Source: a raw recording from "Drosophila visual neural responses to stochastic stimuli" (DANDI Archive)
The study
The authors altered ion channel expression in single cell types of the fly's motion-detection circuit, to ask how the timing of excitatory and inhibitory inputs affects the speed tuning of the direction-selective neurons T4 (light edges) and T5 (dark edges).

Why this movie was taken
It is one of many recordings collected to compare T4/T5 responses between manipulated flies and controls. By its label, this female is a genetic control carrying a cac (calcium channel cacophony) RNAi transgene without a target cell type. T4 and T5 express GCaMP6f (brighter when calcium rises), imaged by two-photon (930 nm) in the optic lobe of a living fly. Left: fluorescence, fixed contrast. Right: dF/F against each pixel's 25th percentile, -40% (black) to +393% (white), so no change is dark grey. The clip covers 0 to 59.69 s of a longer session, 195 frames, 4 raw frames averaged each (about 0.31 s, if 13 Hz is right). Random gratings were among the session's stimuli; what was shown during this clip and when is not stored. No scale. Frames appear already motion-corrected; black margins, jumps, and stripes or uniform flicker from stray stimulus light may be artefacts. The clip was not chosen for its content.

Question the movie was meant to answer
Do calcium signals in T4/T5 of this control fly change during the clip, and if so where and when?

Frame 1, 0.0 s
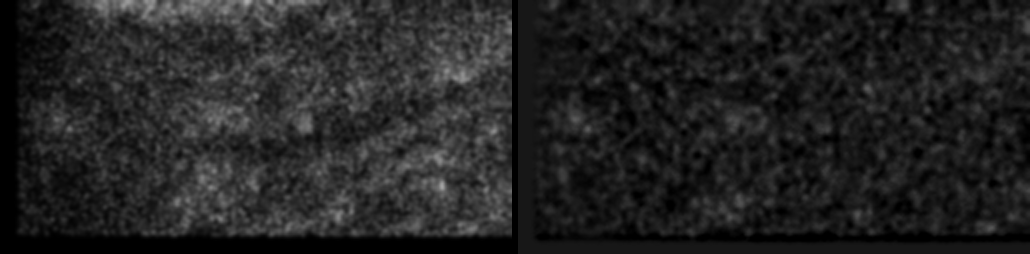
T4 and T5 are the fly's first strongly direction-selective neurons. From other work, T4 dendrites in the medulla collect light-edge signals and T5 dendrites in the lobula collect dark-edge signals, with each cell comparing excitation and inhibition that arrive from neighbouring points in visual space with different delays. Motion in the preferred direction aligns these inputs so that the cell depolarizes, voltage-gated channels admit calcium, and GCaMP6f brightens. The axons then sort by preferred direction into four lobula plate layers, so a moving pattern should light some layers or patches and spare others. The study asks whether changing channels in single cell types shifts input timing and so speed tuning. This control carries the cacophony RNAi transgene with no driver to target it to a cell type, so its circuit should be close to normal.

At the start, most of the neuropil sits near its low-calcium baseline: dF/F is almost uniformly dark and grainy, with only a few faint, slightly raised patches that could be weak activity or photon noise. The brighter bands and clumps in raw fluorescence probably mark dense T4/T5 processes, perhaps lobula plate terminals, rather than active cells, since most barely stand out in dF/F. No layer or group of terminals is clearly responding yet.

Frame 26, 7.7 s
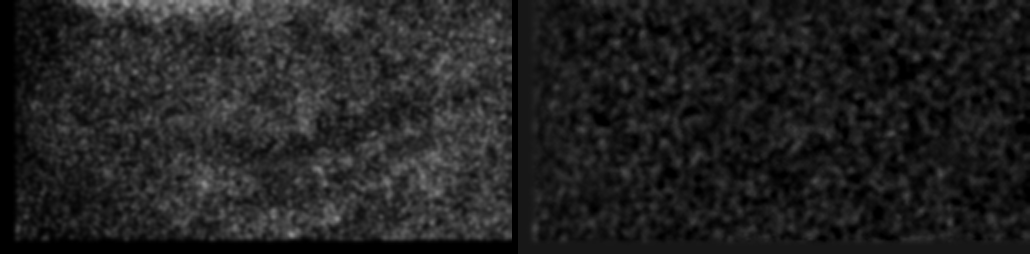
T4 and T5 stay close to resting calcium through these seconds, with no layer or group of terminals showing a sustained response. The faint patches present at the start are largely gone by 1.2 s. A weak, diffuse rise near the middle clump of processes at about 2.5 s is also gone by 3.7 s, and dF/F then stays flat and grainy to 7.7 s.

Some of the clumps are also dimmer in raw fluorescence than at the start, so a little of their initial brightness may have been calcium rather than dense labelling alone. GCaMP6f decays within about a second, so such brief signals could be small calcium transients, but they barely exceed the noise, and slight tissue movement could also produce them.

The quiet probably means that few of these cells are receiving effective preferred-direction motion. Without the stimulus timing, it cannot be told whether the screen was static or the pattern drove them poorly.

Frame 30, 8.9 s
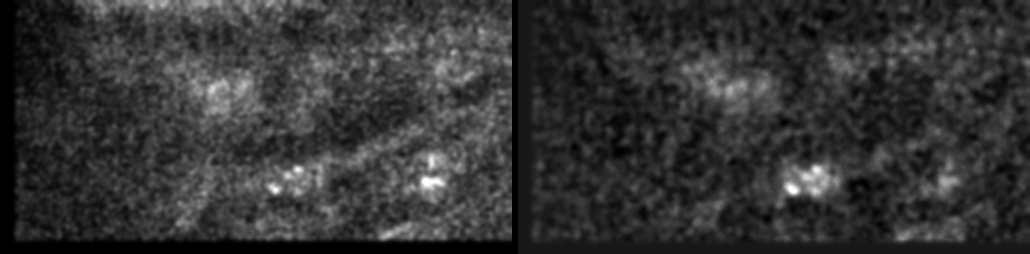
Groups of T4/T5 processes now take up calcium, the first clear response of the clip. Calcium stays near baseline through 8.3 s, then rises at 8.6 s in several separate patches and more strongly by 8.9 s. The largest dF/F increase is in a compact cluster of bright spots, probably axon terminals or boutons; a broader, more diffuse patch of neuropil rises less. A close pair of spots toward the far side, where a thin oblique band crosses the neuropil, gains at least as much raw fluorescence as the cluster, but its dF/F is lower because it starts brighter.

The spaces between the patches also brighten, to a median of about 33% by 8.9 s. This part is much the same in dim and bright tissue, so it is most simply stray light from a brightening screen, and only the local patches standing above it can be read as calcium.

The tissue's landmarks stay within about 1% of the field width, so sideways movement does not explain the patches. Three other flies of the dataset also become active within about two seconds of this moment, so a screen event probably depolarized these cells and opened voltage-gated calcium channels; whether it was motion, a flash or a contrast change cannot be told.

The return of these clumps weakens my first reading that their brightness was mainly dense labelling; some was probably calcium.

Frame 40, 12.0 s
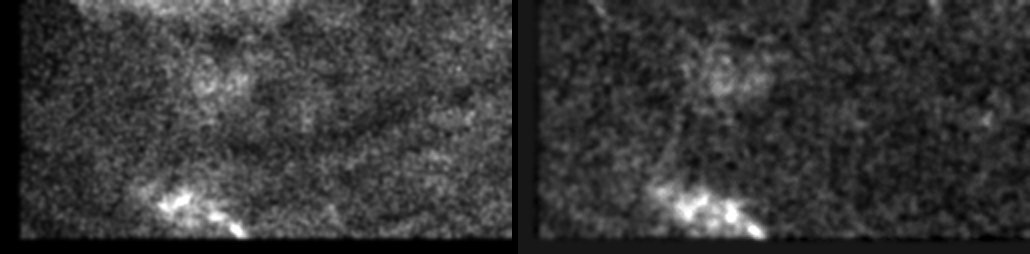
Calcium activity starts to travel through the T4/T5 processes, after about two seconds in which the responding groups held their places. The diffuse patch of neuropil strengthens and becomes more compact from 9.5 to 10.5 s, while the bouton cluster and the pair of spots stay active. The thin oblique band joins in from 9.2 to 9.8 s and has mostly faded by 10.5 s. The cluster is weak by 11.1 s and essentially gone by 11.4 s.

A previously silent group then lights up at 11.1 s on the side of the neuropil opposite the oblique band. The activity moves into a neighbouring branched process by 11.4 s, further along by 11.7 s, and reaches the field edge by 12.0 s, each place going quiet as the next brightens and the response growing stronger.

This is probably one moving edge or bar reaching neighbouring columns in turn, since T4/T5 inputs are retinotopic. Separate local stimuli are less likely, because the steps are regular and three other flies show a sweep in the same direction across the field at the same time in their recordings. The diffuse patch keeps its place throughout, and the tissue's landmarks move by no more than about 1% of the field width, so displacement does not produce the sequence.

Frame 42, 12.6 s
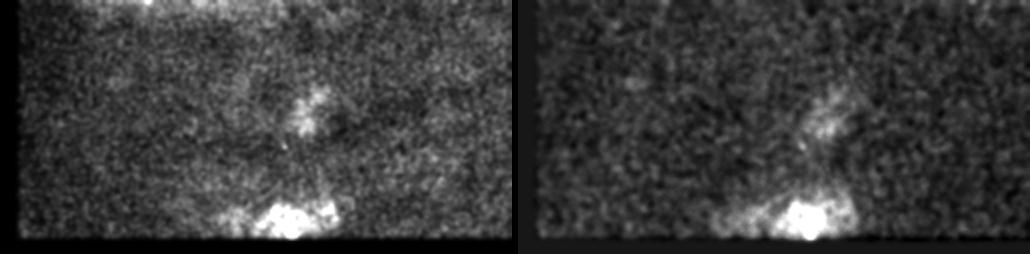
Two separate groups of T4/T5 processes hand their calcium activity on to neighbours in the same general direction, continuing the sweep that began at 11.1 s toward the oblique band's side. Along the edge of the field, the part active at 12.0 s weakens by 12.3 s, while adjacent processes brighten until dF/F saturates. By 12.6 s the peak has moved further along, leaving a weaker trail. The diffuse inner patch, still in place at 12.3 s, dims by 12.6 s as a more distant, compact group lights up.

This probably reflects a moving pattern driving successive retinotopic columns, with two bands or layers sharing the same map. Tissue displacement does not carry the signals sideways: the tissue's landmarks hold within about 1% of the field width while the active zone covers nearly half the field between 11.1 and 12.6 s.

The trail's rapid loss needs no change of focus either. GCaMP6f-type indicators release calcium at about 1 to 5 per second at 20 °C [PMC5138832], so a fall by about half in 0.3 s is possible once calcium entry stops.

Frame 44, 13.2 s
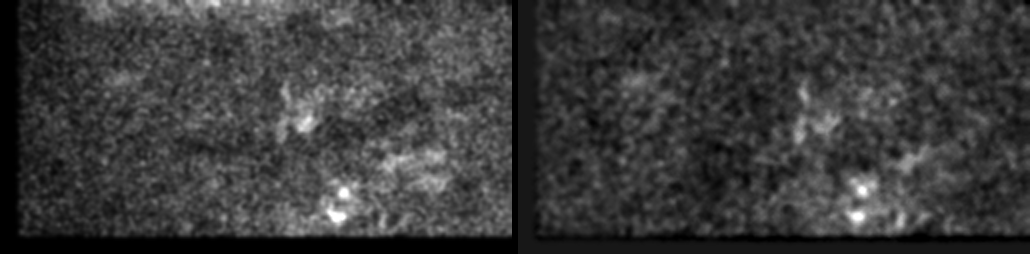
Calcium falls across most of the edge group as the sweep moves past it, and survives longest at its leading side. The broad response that saturated at 12.6 s shrinks by 12.9 s to a weak trail with two brighter patches ahead of it, and by 13.2 s to two compact spots, probably boutons, with fainter activity in processes just beyond. The wave continues in its original direction but drives these columns less strongly. The inner group also dims and breaks up into fine branches, slightly farther along than the patch it replaced.

Calcium entry probably stopped as the effective motion left these columns, and pumps and buffers then cleared the ion. The decline within 0.3 to 0.6 s is steep but within the range of GCaMP6f, and the tissue's landmarks have not shifted, so displacement is not needed to explain the handover.

A clump farther along, at the site of the pair of spots that responded from 8.6 s, rises at 12.9 s in raw fluorescence and by about 80 to 95% in dF/F, so calcium entry may already have begun ahead of the main group. A small change of focal depth cannot be excluded.

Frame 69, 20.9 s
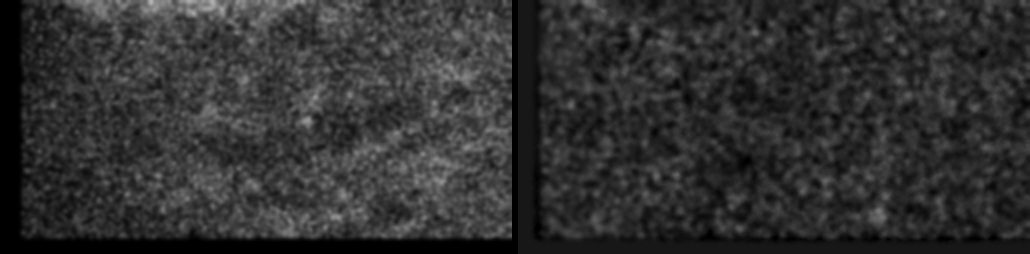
The sweep completes its passage to the far side, and T4/T5 calcium activity then subsides, ending the burst that began at 8.6 s. At 13.8 to 14.5 s the pair of spots beside the oblique band brightens strongly, with dF/F near 250% and 190% at its peak. By 14.5 to 14.8 s the activity has reached two groups at the far-side margin, about 3.5 s after it entered at the opposite side. These groups are weak by 15.7 s and almost gone by 17.2 s.

The pair sits where it was active from 8.6 s, so it is not the 13.2 s spots displaced, and its rise is probably calcium entering the next terminals in line. A brief alignment fault near 14.2 s darkens one margin but leaves landmarks in place.

A faint, rounded patch rises at the opposite side at about 16 s, an oblique strand replaces it at 18.5 s, and neither persists. By 20.9 s no local response remains, although the whole field still sits about 30% above its quiet level. That residue is nearly uniform and probably stray screen light, so this quiet is a lack of effective motion and not a dark screen.

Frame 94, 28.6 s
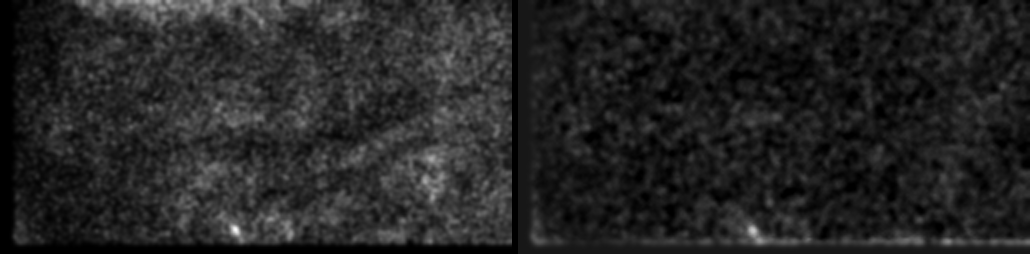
A second, weaker sweep crosses the T4/T5 processes after the lull, again toward the oblique band's side. Calcium first rises faintly and diffusely on the far side from about 21.5 s and breaks into small spots by 23.4 s. A separate front then starts at the opposite side at 23.7 s, reaches the middle by 24.6 s and peaks at 25.2 s as a beaded oblique row, probably terminals. It reaches the far margin by 25.8 s and fades there by about 26.8 s.

Effective motion probably drove successive columns in the same direction as between 11 and 15 s, so the 20.9 s quiet was a pause with cells still able to respond. Three other flies show a sweep in that direction at this time, which ties it to the stimulus. The nearly uniform background falls from about 20 to 30 s, so the moving feature may have been a dark edge, which would favour T5; this is a guess.

The pair of spots beside the band flashes at 27.1 s, a small inner patch rises weakly at about the same time, and by 28.6 s little remains except one compact spot, possibly a bouton. The line along the field edge is an alignment artefact that makes this spot's dF/F less reliable, although it is also bright in raw fluorescence.

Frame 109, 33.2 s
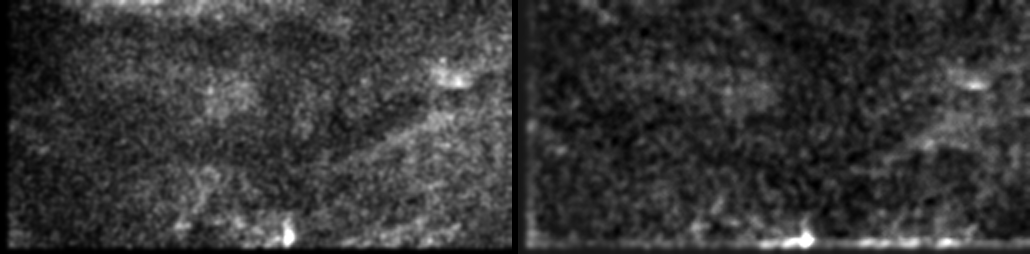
T4/T5 processes rest for about three seconds, then a third bout begins on the neuropil's far side and quickly involves other groups. The compact spot is gone by 29.5 s, and dF/F stays flat and grainy through 32.3 s. Faint patches appear at 32.6 s, and by 32.9 s the oblique band on the far side is clearly raised, ahead of the rest. By 33.2 s that side holds a bright, elongated cluster, probably terminals, above a broader oblique band, while a diffuse inner patch and branched processes near the field edge rise more weakly.

The oblique band was already faintly visible in raw fluorescence during the quiet and brightens in place while the tissue's landmarks stay within about 1% of the field width, so calcium entry explains it better than tissue sliding into view. The edge line makes the strongest edge spot's dF/F unreliable.

The whole field also brightens, from a median near 2% at 32.6 s to about 28% at 33.2 s. That uniform part is probably stray light from a brightening screen, but the patches rise well above it. Three other flies respond within about a second of this time, so a bright moving edge or a flash has probably reached these columns.

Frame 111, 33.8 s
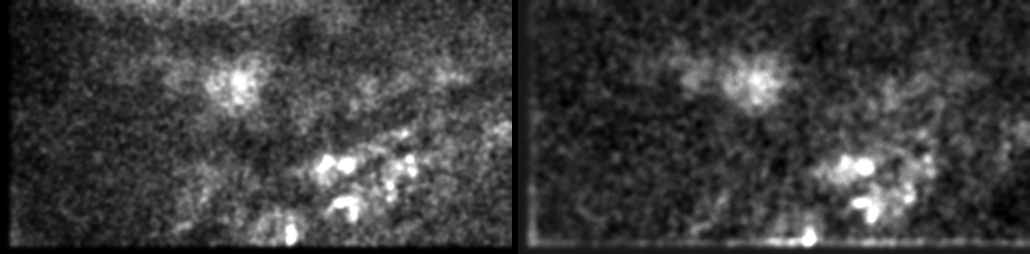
T4/T5 activity strengthens and shifts inward from the far side, with calcium climbing in the inner patch and in a cluster of boutons as the far-side cluster fades. The inner patch brightens at one site through 33.5 and 33.8 s, with a weaker neighbour beside it, as calcium accumulating under sustained drive would. The far-side group broadens at 33.5 s, then is mostly dim by 33.8 s, when intense rounded spots, probably axon terminals, appear further in with quieter gaps between them.

Effective motion has probably reached new columns, and calcium is likely concentrated in boutons because presynaptic calcium channels admit it there. Activity along the oblique band has moved inward since 32.9 s, which a travelling edge explains and which is opposite to the sweeps that crossed the same neuropil after 11 and 23 s.

The tissue's landmarks do not move by more than about 1% of the field width, so the boutons have not slid into place. GCaMP6f can rise this fast and can lose much of its signal in 0.3 s, though a change of focal depth may add to the contrast.

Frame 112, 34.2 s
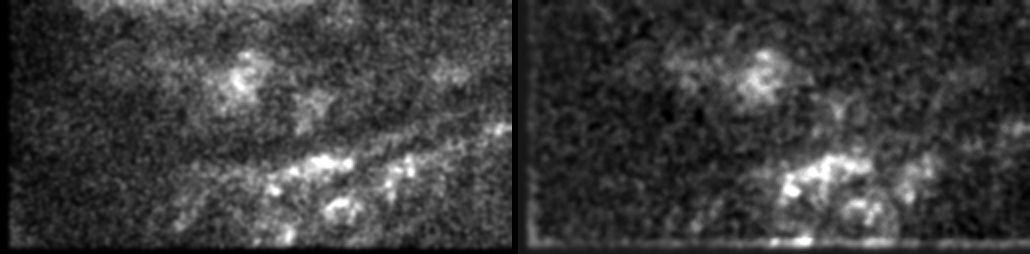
T4/T5 activity continues inward, and calcium now fills a connected, branched stretch of processes where separate boutons were brightest 0.3 s earlier. The two rounded spots give way to a beaded band that extends away from them and ends in a new intense spot, probably another terminal. The lower boutons dim without going dark, and the inner patch stays active but becomes uneven and slightly weaker.

Effective motion has probably recruited neighbouring axons while drive to the first boutons falls, so calcium entry there no longer outpaces clearance. The inner patch and lower boutons keep roughly their places, and the tissue's landmarks stay within about 1% of the field width, so the activity advances without the tissue sliding.

A small change of focal depth remains possible, because an oblique strand and a small patch near the inner group also sharpen in raw fluorescence. It is not required by the speed, however: indicators of this type release calcium at roughly 1 to 5 per second at 20 °C [PMC5138832], so a steep drop within 0.3 s is plausible once entry stops.

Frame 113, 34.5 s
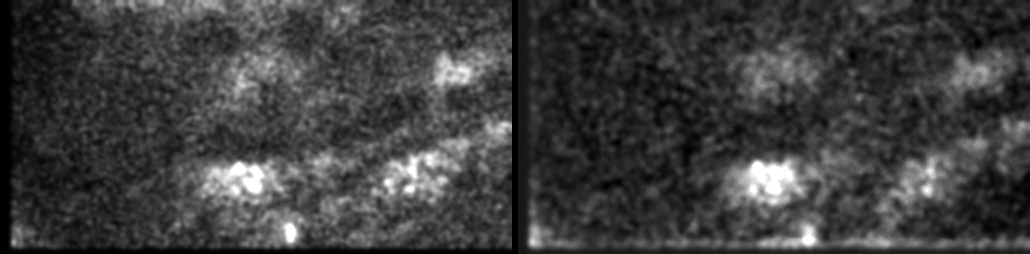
T4/T5 calcium activity moves on again, concentrating in a compact cluster of probable axon terminals just beyond the leading end of the 34.2 s band. Several rounded spots there now saturate dF/F, while the band fades to a weak trail and the ring-like bouton below it goes dark. The inner patch also dims and spreads, but processes on the neuropil's far side brighten in both raw fluorescence and dF/F.

The positions at 33.8, 34.2 and 34.5 s lie in one direction along the neuropil, as expected if a moving edge drives neighbouring retinotopic columns in turn: new terminals admit calcium while those behind lose their drive. The direction is opposite to the sweep that ran along the field edge from 11 to 13 s, and the path lies beside that one instead of exactly on it, as adjacent layers with opposite preferred directions would.

The far-side group rises where a faint patch already lay, so calcium entry probably explains it, but it does not fit the passing front and may have a separate local drive. The bright edge spot and the tissue's landmarks keep their places, so displacement is not the cause.

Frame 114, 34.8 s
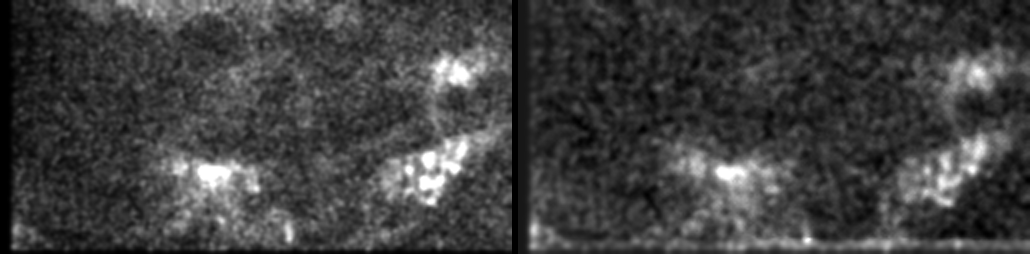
Calcium falls in most of the terminals that saturated at 34.5 s, while the activity moves a further step the same way. Only a short, fused pair of spots stays saturated, toward the leading side of the old cluster; faint processes rise just ahead of it and a dim, broken trail remains behind. Drive has probably passed these columns, and the weak recruitment ahead suggests the response is waning as the front leaves the strongly responding stretch. The inner patch is almost gone.

The far-side processes stay active instead. Their lower band resolves into several rounded spots, probably boutons, and a thin curved process now appears below the upper group. The lower band's raw fluorescence is about three times its level in quiet periods, so this is mainly a calcium rise. It looks weaker in dF/F only because these boutons are bright at rest.

The inner patch has lost more than half its signal since 34.5 s, but it does so in place and at a believable rate for GCaMP6f. With the tissue's landmarks unmoved, the retinotopic sweep remains the best reading, while the standing far-side response needs a second explanation, perhaps prolonged local drive.

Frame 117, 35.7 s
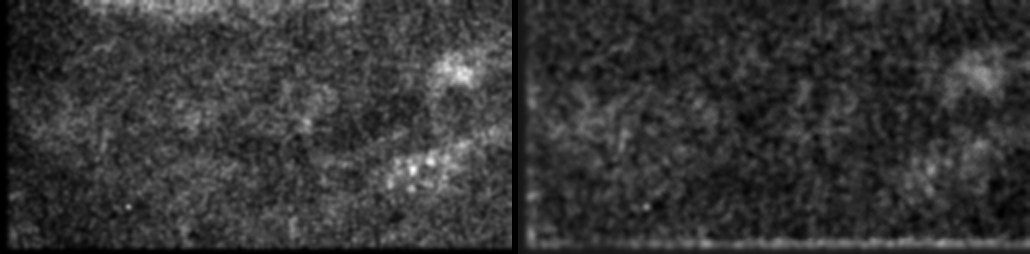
T4/T5 activity makes two further, weakening steps along the same path, then the third bout fades. By 35.1 s the pair saturated at 34.8 s is near baseline, and a group just beyond it has brightened around one intense spot, probably a terminal. At 35.4 s only a diffuse rise remains there, with a faint strand farther ahead, and by 35.7 s both are almost lost in the noise. Effective motion probably reached successive retinotopic columns until it left the imaged part of the map, about 2.5 s after the band first brightened.

The far-side processes instead hold their place. The lower band dims steadily from its 34.8 s peak and has lost nearly two thirds of its rise by 35.7 s, while the upper group stays near its maximum through 35.4 s and only then starts to fall. Such gradual declines fit calcium clearance, and the lower band's remaining spots are still above their resting brightness.

Because that group stayed still as the other advanced, the sweep cannot be a movement of the whole tissue. Its standing response also shows that some processes keep admitting calcium after the front has passed, perhaps because other stimulus features still drive them.

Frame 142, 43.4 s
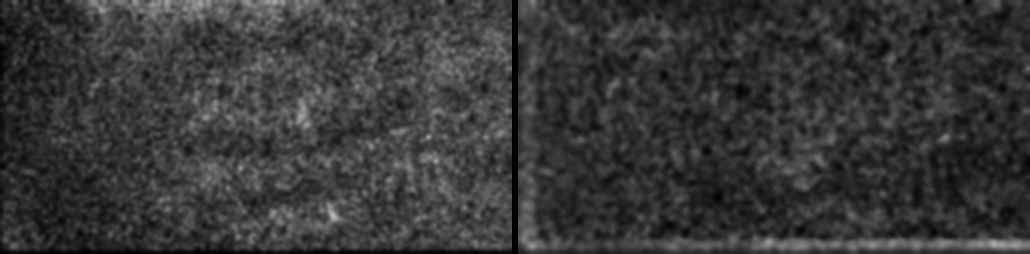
Calcium in the upper far-side T4/T5 group rises once more before the population returns to rest, so the third bout was not finished at 35.7 s, as I had said. At 36.9 s this group is brighter in raw fluorescence and dF/F and extends toward the field's margin, while the lower band has dimmed. The upper processes probably received renewed drive that the lower ones did not. The upper group is faint by 38.2 s and flat in dF/F by 39.4 s, slow enough for ordinary calcium clearance.

A weak response follows elsewhere: from 40.0 s a compact patch rises in the middle neuropil, more diffuse ones join it, and the response peaks at 41.2 s in a small bright group next to the first patch. It mostly fades by 42.2 s, and by 43.4 s only a faint middle patch remains, close to noise. No front crosses the field, so this is probably local or untuned drive.

The lower band's spots are also lost from raw fluorescence, as falling calcium alone would do, since they had brightened about threefold above rest. The whole field still sits nearly 40% above its quiet level at 43.4 s, nearly uniformly, probably because the screen remains bright.

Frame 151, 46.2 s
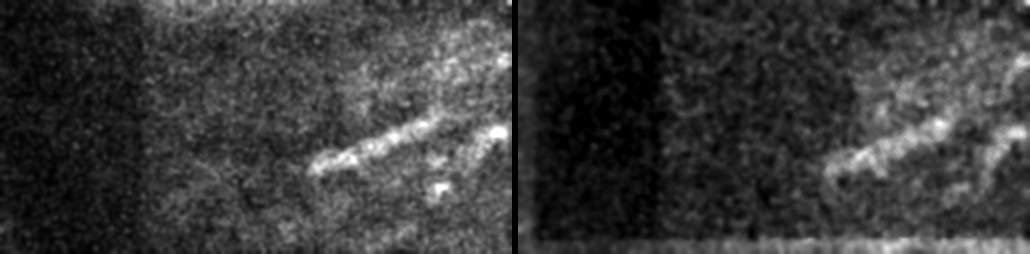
T4/T5 processes rest for about two more seconds, then begin a fourth bout on the neuropil's far side. The faint middle patch is lost in noise by 43.7 s, and dF/F has no local response through 45.2 s. At 45.5 s, the far-side neuropil and a compact spot, probably a terminal, brighten modestly near the field's margin. At 45.8 s the oblique band itself rises along with the margin spots, and by 46.2 s this beaded band, a branched process and the diffuse upper neuropil are bright in both raw fluorescence and dF/F.

Effective motion has probably depolarized a group of neighbouring columns, admitting calcium along their processes. Three other flies respond at this point too, which makes a stimulus the likely trigger.

The alignment jump at 46.2 s leaves a wide dark margin and a second brightness step, so the size of dF/F there is unreliable. The band's position is not in doubt, because it was already visible in the same place at 45.8 s and the tissue's landmarks stay within about 1% of the field width. Tissue entering from outside the field is therefore unlikely, and local calcium entry is the better explanation.

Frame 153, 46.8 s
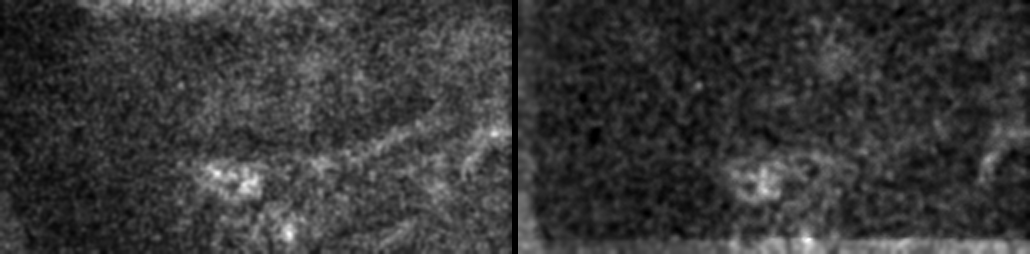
Calcium activity in the fourth bout retreats from the far side and passes to processes deeper in the neuropil. The oblique band's dF/F peak moves from its outer part at 46.2 s to its inner tip by 46.5 s, while the diffuse upper neuropil dims. By 46.8 s the band is almost at baseline, and a new cluster of small spots, probably terminals, is active just beyond that tip. A moving pattern has probably driven successive retinotopic columns, each losing calcium as its drive passes, in the same direction and along nearly the same path as the sweep at 33 to 35 s.

The band holds its place at 46.5 s even as the wide margin disappears. A thin strand remains along the same path in raw fluorescence at 46.8 s, and the branched process stays put while weakening, which favours falling calcium over sideways displacement. A loss this fast is possible for GCaMP6f, though a slight focal shift may add to it. The edge spot that flashes at 46.5 s overlaps the alignment line, making its dF/F unreliable.

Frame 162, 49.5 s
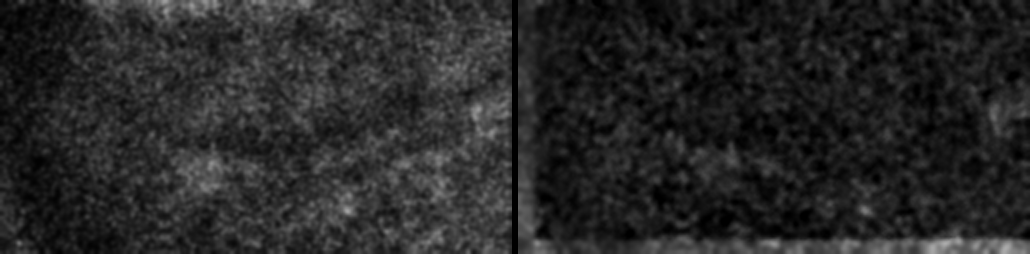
The fourth bout travels two clear steps further along the same path, then T4/T5 calcium returns to near baseline. At 47.1 s the cluster just ahead of the 46.8 s site gives the strongest response of this bout, saturating dF/F in places, and it has broadened and softened by 47.4 s as a faint patch rises ahead of it. By 47.7 s that leading site, on the side opposite the oblique band, holds the strongest response, a group of small spots that are probably terminals. It is faint by 48.0 s and gone by 48.6 s, with nothing active beyond it. Effective motion has probably crossed the imaged part of the retinotopic map in about two seconds and then left, so calcium is cleared without renewed entry.

The older site stays dimly visible in raw fluorescence with little dF/F through 49.5 s, as labelled processes at rest would, and the tissue's landmarks have not shifted, so the cluster did not slide to the new site.

The far-side branched process also fades, leaving a weak patch near the margin at 49.2 and 49.5 s. The uniform background falls too, from a median near 30% at 46.8 s to 2% at 49.5 s, probably because the screen dimmed. A dark edge, which would favour T5, could explain both, but this is a guess.

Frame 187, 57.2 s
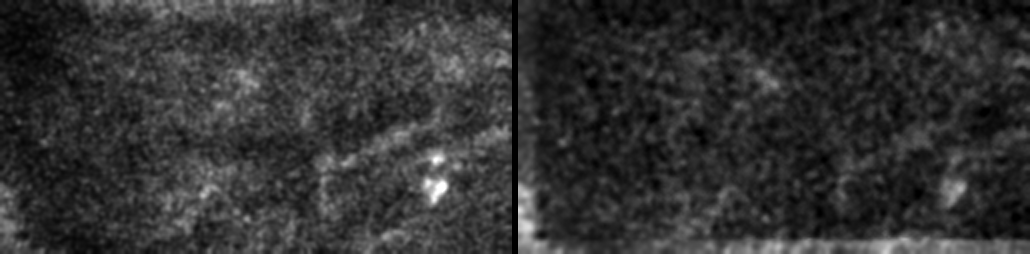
T4/T5 calcium rests for about seven seconds, then several groups begin to respond again. The weak far-side patch near the margin is gone by 50.8 s. Apart from a faint patch in the upper neuropil around 51 s and a lone compact spot, perhaps a bouton, at 56.0 s, dF/F stays flat and grainy through 56.3 s, so the columns that the fourth bout crossed were probably not driven again.

From 56.6 s the pair of spots beside the oblique band and a cluster near the field edge start to rise. By 57.2 s the pair is intense in raw fluorescence, and its dF/F reaches about 190% at the lower spot and 90% at the upper. The spots are bright at rest, so the rise looks modest in dF/F, but raw fluorescence at the lower one has grown nearly threefold, which favours calcium entry over labelled tissue merely returning to focus. An oblique strand and a fine branch also sharpen, and a faint inner patch appears.

The tissue's landmarks stay within about 1% of the field width. The field as a whole brightens from a median near 1% to 21% between 56.6 and 57.2 s, as at the start of the first and third bouts, which suggests that the screen has brightened and the visual drive has returned.

